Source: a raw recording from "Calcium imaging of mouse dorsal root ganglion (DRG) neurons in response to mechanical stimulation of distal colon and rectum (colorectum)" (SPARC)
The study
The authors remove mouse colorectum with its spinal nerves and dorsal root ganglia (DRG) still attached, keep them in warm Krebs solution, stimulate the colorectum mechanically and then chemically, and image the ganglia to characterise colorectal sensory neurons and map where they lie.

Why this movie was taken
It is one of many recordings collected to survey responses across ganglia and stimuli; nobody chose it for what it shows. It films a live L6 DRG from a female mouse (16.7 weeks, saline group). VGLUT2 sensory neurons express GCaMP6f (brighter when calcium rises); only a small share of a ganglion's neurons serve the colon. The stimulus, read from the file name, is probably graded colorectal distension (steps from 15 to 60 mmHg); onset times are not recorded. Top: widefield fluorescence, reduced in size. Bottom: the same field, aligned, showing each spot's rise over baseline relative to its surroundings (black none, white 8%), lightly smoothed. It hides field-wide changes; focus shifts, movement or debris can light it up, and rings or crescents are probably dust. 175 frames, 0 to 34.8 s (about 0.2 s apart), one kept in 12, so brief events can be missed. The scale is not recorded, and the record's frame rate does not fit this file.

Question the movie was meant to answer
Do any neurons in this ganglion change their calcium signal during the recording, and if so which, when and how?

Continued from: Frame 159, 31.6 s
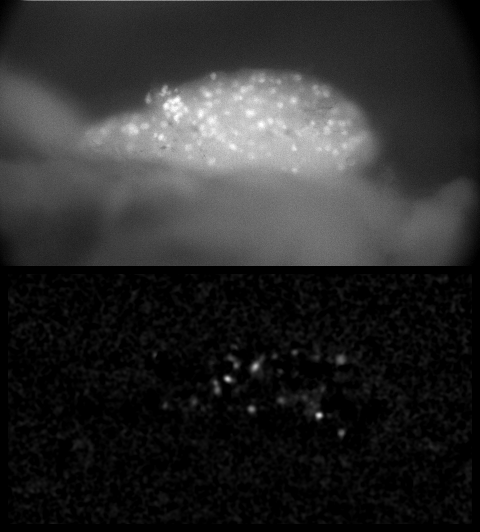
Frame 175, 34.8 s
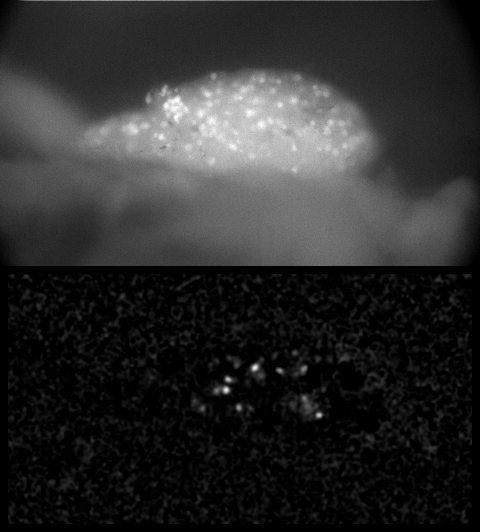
The recording ends with the ganglion at rest and several neurons active without any further distension step. The neuron just above the lower margin stays compact and bright, about 7 s after its latest onset, so sustained spiking is likely. Diffuse glow beside it from 32.2 s may be another neuron out of focus.

The original lower-margin neuron, silent since about 20 s, flashes briefly: it gains about 7% between 32.0 and 32.4 s and fades over about a second. A short burst fits this, and it shows that the cell had stopped firing rather than left view.

The mid-ganglion streak tightens into a bright, compact soma by 33.2 s and persists, so firing deserves more weight, though refocusing could contribute. In the lower mid-ganglion, one soma brightens as its neighbour fades, as independently firing cells would. The lower-margin soma toward the blunt end fades by 33.2 s and flickers back once.

The mid-ganglion neuron that first rose at 6.6 s returns over the last three frames, gaining about 12%, as renewed firing would produce. Two somata nearer the upper edge also strengthen toward the end. The neurons that followed the four steps stay quiet.

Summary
This L6 ganglion holds sensory neuron somata whose axons run to peripheral targets and the spinal cord. Spikes invading a soma open calcium channels and brighten GCaMP6f; pumps and stores then lower calcium again. The whole ganglion is displaced four times, at about 4.2–8.8, 10.4–15.3, 17.0–22.0 and 23.4–28.4 s, by roughly 2, 9, 17 and 25% of a soma's width. These are very probably the distension steps: published work on this preparation used 5 s steps of 15, 30, 45 and 60 mmHg [PMC6513768], and companion distension recordings show similar graded sequences, while a mucosal-shear recording does not.

About nine somata and several broad patches brighten during these steps. The signals lag the movement, halving about 0.2–0.7 s after release, so I now read them as stretch-evoked calcium. Another group fires without following the steps.

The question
Yes. An upper-edge soma toward the blunt end rises 6–12% in all four steps, no more in the largest displacement than in the smallest. A blunt-end soma responds to all four and adapts; a second upper-edge soma and a mid-ganglion soma also respond from the first step. A lower mid-ganglion soma and an upper-edge soma respond clearly only from the second step and more strongly with each, like higher-threshold afferents. The soma beside the tapered-end cluster is weak in the first step. Most somata change by less than 1%. The two strongest all-step responders and the graded upper-edge cell also flash in the shear recording of the same field, where the ganglion scarcely shifts.

Cells that do not follow the steps include the original lower-margin neuron (bursting until about 17 s, silent from about 20 s, one flash at 32.4 s), the mid-ganglion neuron from 6.6 s, the neuron active at 5–15 s and again from 27.6 s, and a lower-margin soma toward the blunt end that flashes repeatedly. Pressures and colonic identity are inferred from timing, not recorded.

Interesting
1. Afferents seem to encode pressure differently: some saturate at the first step, others grade upward, and one shifts from a brief to a sustained response. Confidence is high that these cells respond to the steps and moderate for their classes. Synchronised pressure records, with steps in shuffled order, would test this.

2. Neurons outside the stimulus pattern burst or fire for seconds. They may be spontaneously active, serve other organs or be irritated by dissection. Confidence in calcium activity is fairly high, in its cause low. Silencing the nerve with lidocaine, which stopped such firing in a mouse inflammation model [PMC11017743], would separate firing driven from the periphery from firing that starts in the ganglion.

3. The blunt-end patches follow the steps but are too broad to be one cell. In recordings of the same ganglion at other focal planes, compact responding somata lie in the same region, so the patches are probably out-of-focus afferents. Confidence is moderate, since tilt may add to them. Volumetric imaging with a calcium-independent marker would settle this.

